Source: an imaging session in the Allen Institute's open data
# An on–off neuron in motor cortex, and neighbours that fire when the licking stops

One neuron in this mouse's motor cortex was put in control of a water spout, and it was unlike the cells recorded around it. They mostly fired brief bursts, a few times a minute at best. It switched between two levels and spent half the session at the upper one. It came on when a trial began, came on again when the mouse licked, and stayed on for about two seconds after the tongue had stopped.

Beneath that steady plateau the local circuit changed hands. Three neighbours were most active during licking, and five others peaked just after the last lick, whether the bout had been short or long. The controlling neuron spanned both groups, as though it reported that this patch of cortex was busy without saying with what. So active a cell, paired with a lenient threshold, made the task easy. The mouse collected water on its first 81 trials in a row, and the neuron showed no clear sign of learning.

## The circuit and the task

Layer 2/3 of motor cortex combines input from sensory cortex, frontal cortex and thalamus and passes its activity to the deep layers that command movement. A brain–computer interface tests how flexible this layer is by making reward depend on one chosen cell, the conditioned cell. In published work with this task, mice raised that cell's activity 2.2-fold within 40 trials while most surrounding cells changed little (Daie and colleagues, 2026, preprint). Those cells were deliberately chosen for being highly active yet responding weakly at the start of a trial.

Here, 24 hand-picked cells were followed 125 µm deep in the primary motor cortex of a head-fixed male mouse nearly eight months old. The mouse carried the red calcium indicator jRGECO1a under the Thy1 promoter, which labels mostly projection neurons (Dana and colleagues, 2018). Activity is given as the percentage rise in fluorescence above a cell's resting level, and changes in that percentage as points.

About 100 seconds of recording without a task preceded 134 trials in 25 minutes. On each trial the spout withdrew and a tone sounded. Whenever the conditioned cell was brighter than a fixed threshold, the spout stepped back towards the mouse, faster for brighter signals and about 0.8 s behind the cell. The cell had 10 s to bring the spout in, and the mouse then had 10 s to lick and release the water. After two seconds for drinking, the cell had to stay below threshold for half a second, and the next tone followed 1.5 s later. The spout arrived on 131 trials, and the mouse drank on 122.

## One cell has two states, while its neighbours fire sparsely

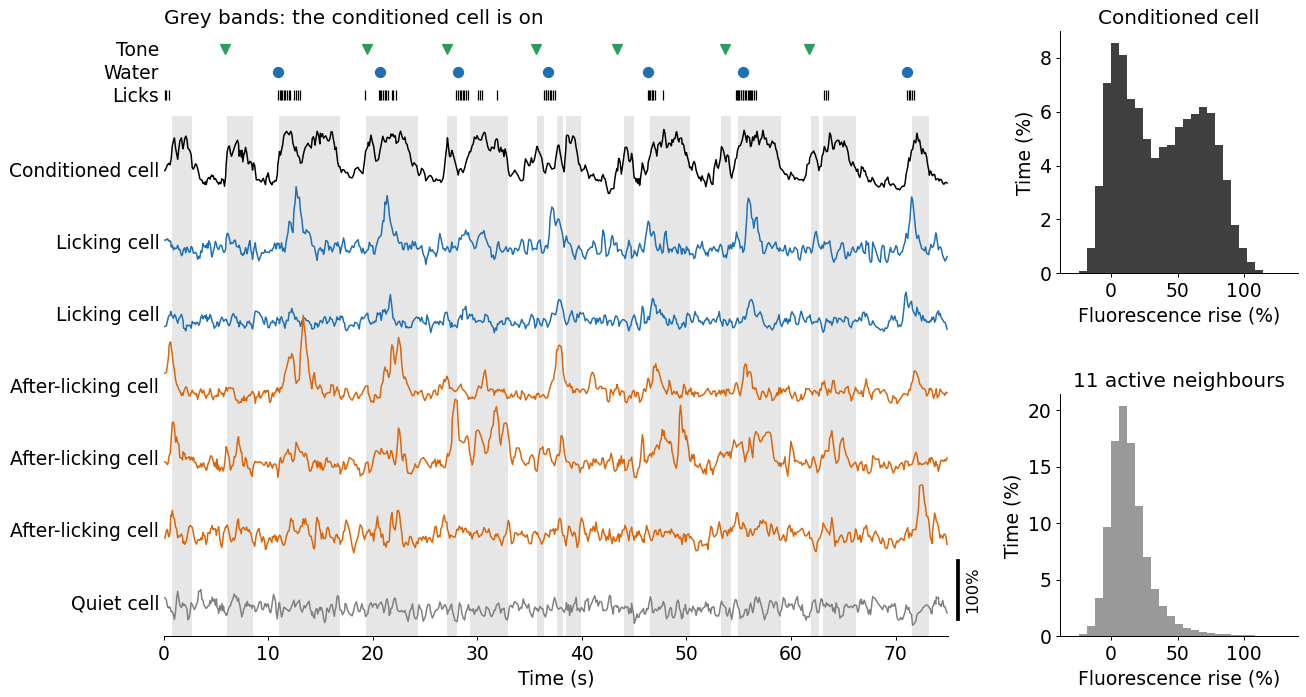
The conditioned cell's brightness gathered around two broad peaks, about 5% and 70% above rest. It was in the upper, "on" state for 52% of the task, in 322 episodes. The median episode lasted 1.6 s and the longest 12.6 s, and episodes longer than 3 s made up nearly two thirds of the time spent on. The cell already switched in this way before the task, when it was on 40% of the time.

Eleven neighbours were clearly active. They produced 0.9 to 5.5 detectable calcium transients a minute, with a median of 3. A typical transient lasted 1 to 1.5 s and rose by 45 to 70 points, and transients filled only 2 to 14% of each cell's time. One of the eleven mostly showed slow, shallow swells that loosely followed the conditioned cell. The other twelve cells were nearly quiet, with between none and 16 transients in the whole session. Small events would have been lost in noise, so these rates describe bursts and not individual spikes.

The plateaus most likely reflect seconds of sustained firing. A slowly decaying indicator is unlikely to explain them, since the cell typically fell from 60% to 20% in 0.8 s when one ended. Their flat tops could partly reflect an indicator nearing saturation.

## The on state marks when the neighbourhood is active

Of the 822 transients in the active neighbours, 85% peaked while the conditioned cell was on, against 52% expected by chance. Every one of the eleven showed this bias, at 70 to 98%. Shared responses to water were not the whole reason. Well away from licks and rewards the figure was 65% against a chance level of 31%, and before the task began it was 85% against 40%.

Together the eleven neighbours predicted 43% of the conditioned cell's variance in held-out stretches of the session. The twelve quiet cells predicted 3%. A general glow from surrounding axons and dendrites should have appeared in the quiet cells too, so the coupling seems to belong to particular neurons. The conditioned cell's mean correlation with the active cells was 0.32, compared with 0.19 among the others, although its cleaner signal gives it an advantage in that comparison.

These relationships predated the day's training. Pairs of active cells that fluctuated together before the task also did so during it, with a correlation of 0.70 across the 66 pairs.

Two mechanisms would fit. The conditioned cell may pool input from many local neurons, or it may receive an unusually large share of a movement or arousal signal that also enables its neighbours to fire. The recording cannot separate them.

## The cell comes on at trial onset and again with licking

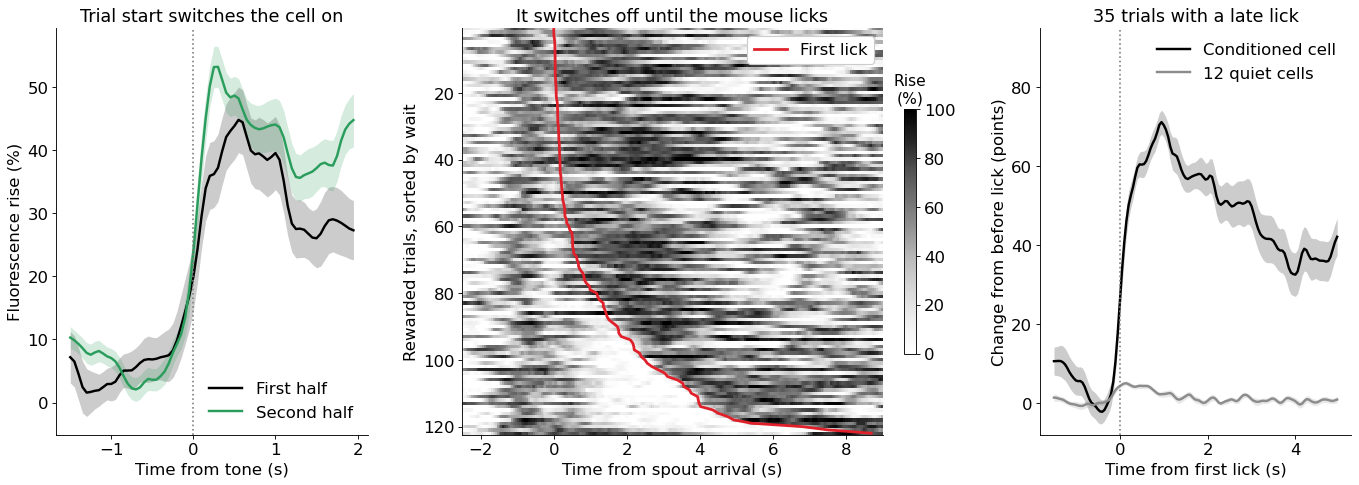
The cell was off just before 66 of the trials (left panel). On 88% of these it was on within a second of the tone, compared with 40% after equally quiet moments elsewhere in the session. Its fluorescence climbed from 5% to 45% and was halfway up at about the time of the tone, some 0.2 s after the spout began to withdraw. The two cues came too close together to say which was the trigger. The response was just as large on the 51 trials with no lick recorded within a second of the tone. Licks at a withdrawn spout would go undetected, but the neighbours that follow licking barely responded, so the tongue was probably not the cause.

The mouse often left the spout untouched for a while after it arrived, and these waits exposed a second response (middle panel). The cell fell silent even though water was within reach, then came on again, starting just before the tongue made contact. On the 35 trials with waits longer than 1.5 s, it rose from 4% before the lick to 66% after it, and increased on 34 of them (right panel). So its activity did not bridge the wait for water. Nor did it need a fresh reward: 54 lick bouts that released no water raised it by 26 points.

Licking does move the brain, but movement of the tissue accounts for little of this. The quiet cells brightened by at most 5 points after those late licks. Measured brain motion explained about a tenth of the conditioned cell's variance, and about four fifths of its lick response remained after allowing for it.

A cell that answers both the start of a trial and the animal's own licking is probably following something common to the two, such as a body movement or a jump in arousal. Before the task, all five microscope restarts that found the cell off were followed by an on state within about a second. Equipment noise may have stirred the mouse, though five cases prove little.

## The circuit changes hands at the last lick

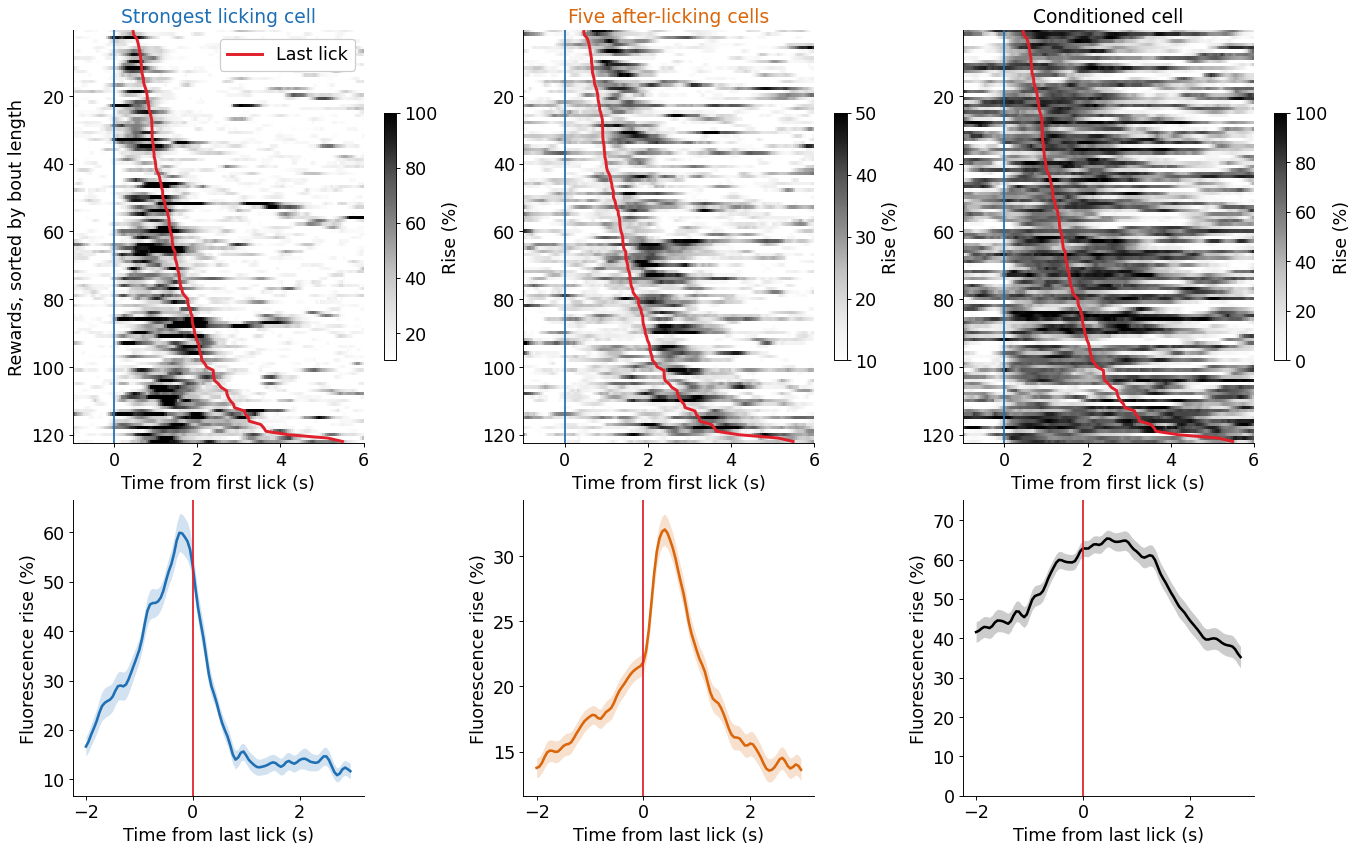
After each reward the mouse licked about six times a second, for a median of 1.4 s. Averaged from the first lick, the neighbours seemed to form a fixed sequence lasting about two seconds. But bouts varied in length, mostly between 0.6 and 3.2 s, and this variation showed that the later cells were tied to the end of the bout.

Three cells were active mainly during drinking. They reached half their peak 0.15, 0.35 and 0.4 s after the first lick and rose by 12 to 40 points. The strongest gave a transient after 75% of rewards and collapsed as soon as the tongue stopped (left panels). It also responded, at about a third of the size, to bouts without new water. The other two barely responded to those bouts, so they may need water in the mouth or simply longer licking.

Five different cells peaked 0.3 to 0.8 s after the last lick (middle panels). When bouts were short, around 0.8 s, their joint peak came 1.2 s after the first lick. When bouts were long, around 2.4 s, it came at 2.8 s. Lengthening the bout by 1.6 s thus delayed these cells by 1.6 s, which rules out a fixed delay from reward. Their mean activity stepped up by 9 points across the last lick, three times the step obtained when bout lengths were swapped between nearby trials (p < 0.001).

The group was more dependable than its members. Its mean rose after 98 of the 122 bouts, but each cell gave a distinct transient after only 19 to 41% of them. At least one of the five fired after 78% of bouts, and all five did so only once. The group also rose, by 5 points, at the end of bouts without new water, although not every cell did so on its own. Brain motion did not explain the step, and the quiet cells dimmed slightly at that moment.

The two groups overlapped. One of the five was already up by 18 points during licking, more than the two weaker licking cells. The slowly swelling neighbour rose by 16 points and stayed raised afterwards. The conditioned cell ran straight through the handover, at 58% just before the last lick and 64% just after (right panels). Its plateau ended a median of 2.3 s after the licking did.

Signals related to ending a lick bout are known in the cerebellum, where Purkinje cells ramp up before the bout stops (Gaffield and colleagues, 2022). The cortical cells here mostly rose afterwards, so they are unlikely to be the command to stop. They could be rebounding from inhibition during licking, or taking part in whatever the mouse does next, such as swallowing or shifting its forelimbs. One observation favours a following movement. On trials that began with the conditioned cell off, three of the five also responded to the start, by 7 to 12 points, whereas none of the licking cells rose by more than about 4.

## Most of the cell's output came too late to earn anything

Only about 9% of the conditioned cell's above-threshold output went into bringing the spout within reach, largely because that took only 15% of the session. Some 78% came between a reward and the next trial, a period that took up 62% of the session and in which the cell could earn nothing.

This activity had a cost, because a new trial could not begin until the cell fell quiet. The requirement added a median of 3.4 s after each reward and 500 s in total, a third of the session. The cell was in its on state for 64% of that waiting time. By comparison, the spout took a median of only 1.2 s to arrive.

The mouse therefore had more time to gain by turning this cell off than by turning it on. The wait did shorten, from 5.1 s in the first quarter to 3.0 s in the last, but apparently because the fading signal slipped below threshold sooner. Activity after reward did not shrink. It rose from 52% to 70% relative to the cell's own resting level, although about half of that rise disappeared when brightness was judged against the quiet cells instead. A plausible reason for its persistence is that the plateau is bound to drinking and its aftermath, and that an unsignalled delay of a few seconds is a weak teacher.

## The rule was met before the day's training began

The threshold sat at about the cell's median brightness before the task, only 8% above its resting level as the task began. The spout reached top speed at the level of an ordinary plateau. When the pre-task activity was replayed through this rule, it brought the spout in within 10 s from every starting moment tried, in a median of 2.2 s. During the first quarter of the task, randomly chosen starting moments also always succeeded, in 0.7 s against 0.9 s for the real trials.

Early success hardly needed the on state. In the first quarter, noise and small fluctuations kept the cell above threshold for nearly half the time it was off. Its off periods alone, replayed end to end, brought the spout in from most starting moments, in about 6 s. The plateaus mainly added speed.

With so little to gain, the cell did not become more active during trials. Its activity in the first second averaged 44% in the first quarter of the session and 42% in the last, and showed no upward trend over the first 40 trials. On trials that began with the cell off, the response was somewhat larger in the second half than in the first, 43 against 34 points, but there was no reliable trend across trials (p = 0.5).

A high success rate here therefore says little about voluntary control of a neuron, and there were no early failures to drive a change. Training on earlier days may have shaped the cell's dynamics, but the mouse's history is unknown.

## Late failures came with a fading signal and less licking

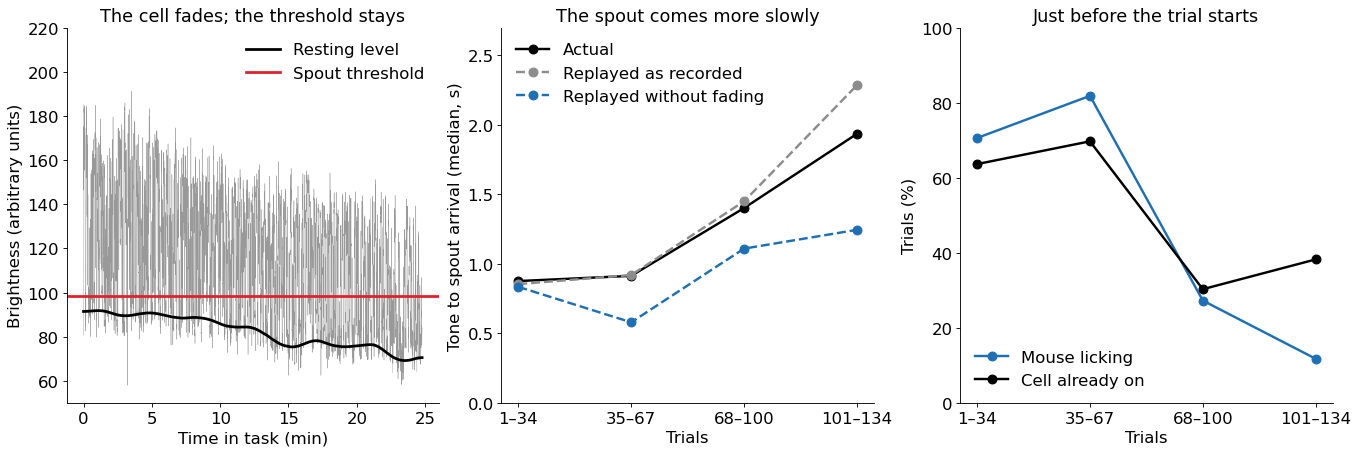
Performance worsened. The median time to bring the spout in grew from 0.9 s in the first quarter to 1.9 s in the last, and all 12 unrewarded trials came after trial 81.

Much of the slowing appears to be optical. All 24 cells dimmed, probably through bleaching or drift. The quiet cells lost 16% of their brightness and the conditioned cell's resting level fell by 22%, while the threshold stayed fixed (left panel). The same firing therefore bought less movement. Replaying the recorded signal through the rule reproduced real arrival times closely, with a rank correlation of 0.95. Undoing just the dimming seen in the quiet cells cut the replayed time in the last quarter from 2.3 s to 1.25 s (middle panel). This removed about 70% of the slowing and rescued all three trials on which the spout never arrived.

The mouse changed too. It licked in the two seconds before the tone on 51 of the first 67 trials but only 13 of the last 67 (right panel). With such licking, the cell averaged 39% just before the trial, and without it 13%. Because the spout lagged the cell, this activity gave a head start. On 36 trials, 30 of them in the first half, the spout arrived sooner after the tone than the lag itself, so it was probably driven largely by firing that preceded the tone.

Licks fell from about 20 to 7 per trial across the session. On nine of the twelve unrewarded trials the neuron did its part and delivered the spout, but no lick followed. Waning thirst is the natural explanation, although a tongue that missed the spout would look the same. Yet on rewarded trials the mouse grew prompter, licking 1.3 s after the spout arrived in the first quarter and 0.2 s after in the last.

## What kind of cell is this?

What this one session shows is a partial division of labour. Sparse, individually unreliable cells distinguished licking from the moment after it, while one broadly active cell covered both, along with the start of the trial. With 24 selected cells, it cannot say how common either kind is. No pupil, limb or face measurements were available, so arousal and unseen movement remain live explanations for the on state.

In other work, fast-spiking inhibitory neurons of mouse premotor cortex fired for longer than pyramidal cells during licking and responded with less regard to the type of movement (Giordano and colleagues, 2023). That resembles the conditioned cell, and it is tempting to guess that it is an interneuron pooling its neighbours' activity. Against this, Thy1 lines generally do not label inhibitory cells (Dana and colleagues, 2018). An unusually active pyramidal neuron remains the default, although this mouse also received an injection of unrecorded content that could have labelled other cells. Whichever it is, a cell that comes on with its surroundings can run a lenient interface well while leaving the animal very little to learn.

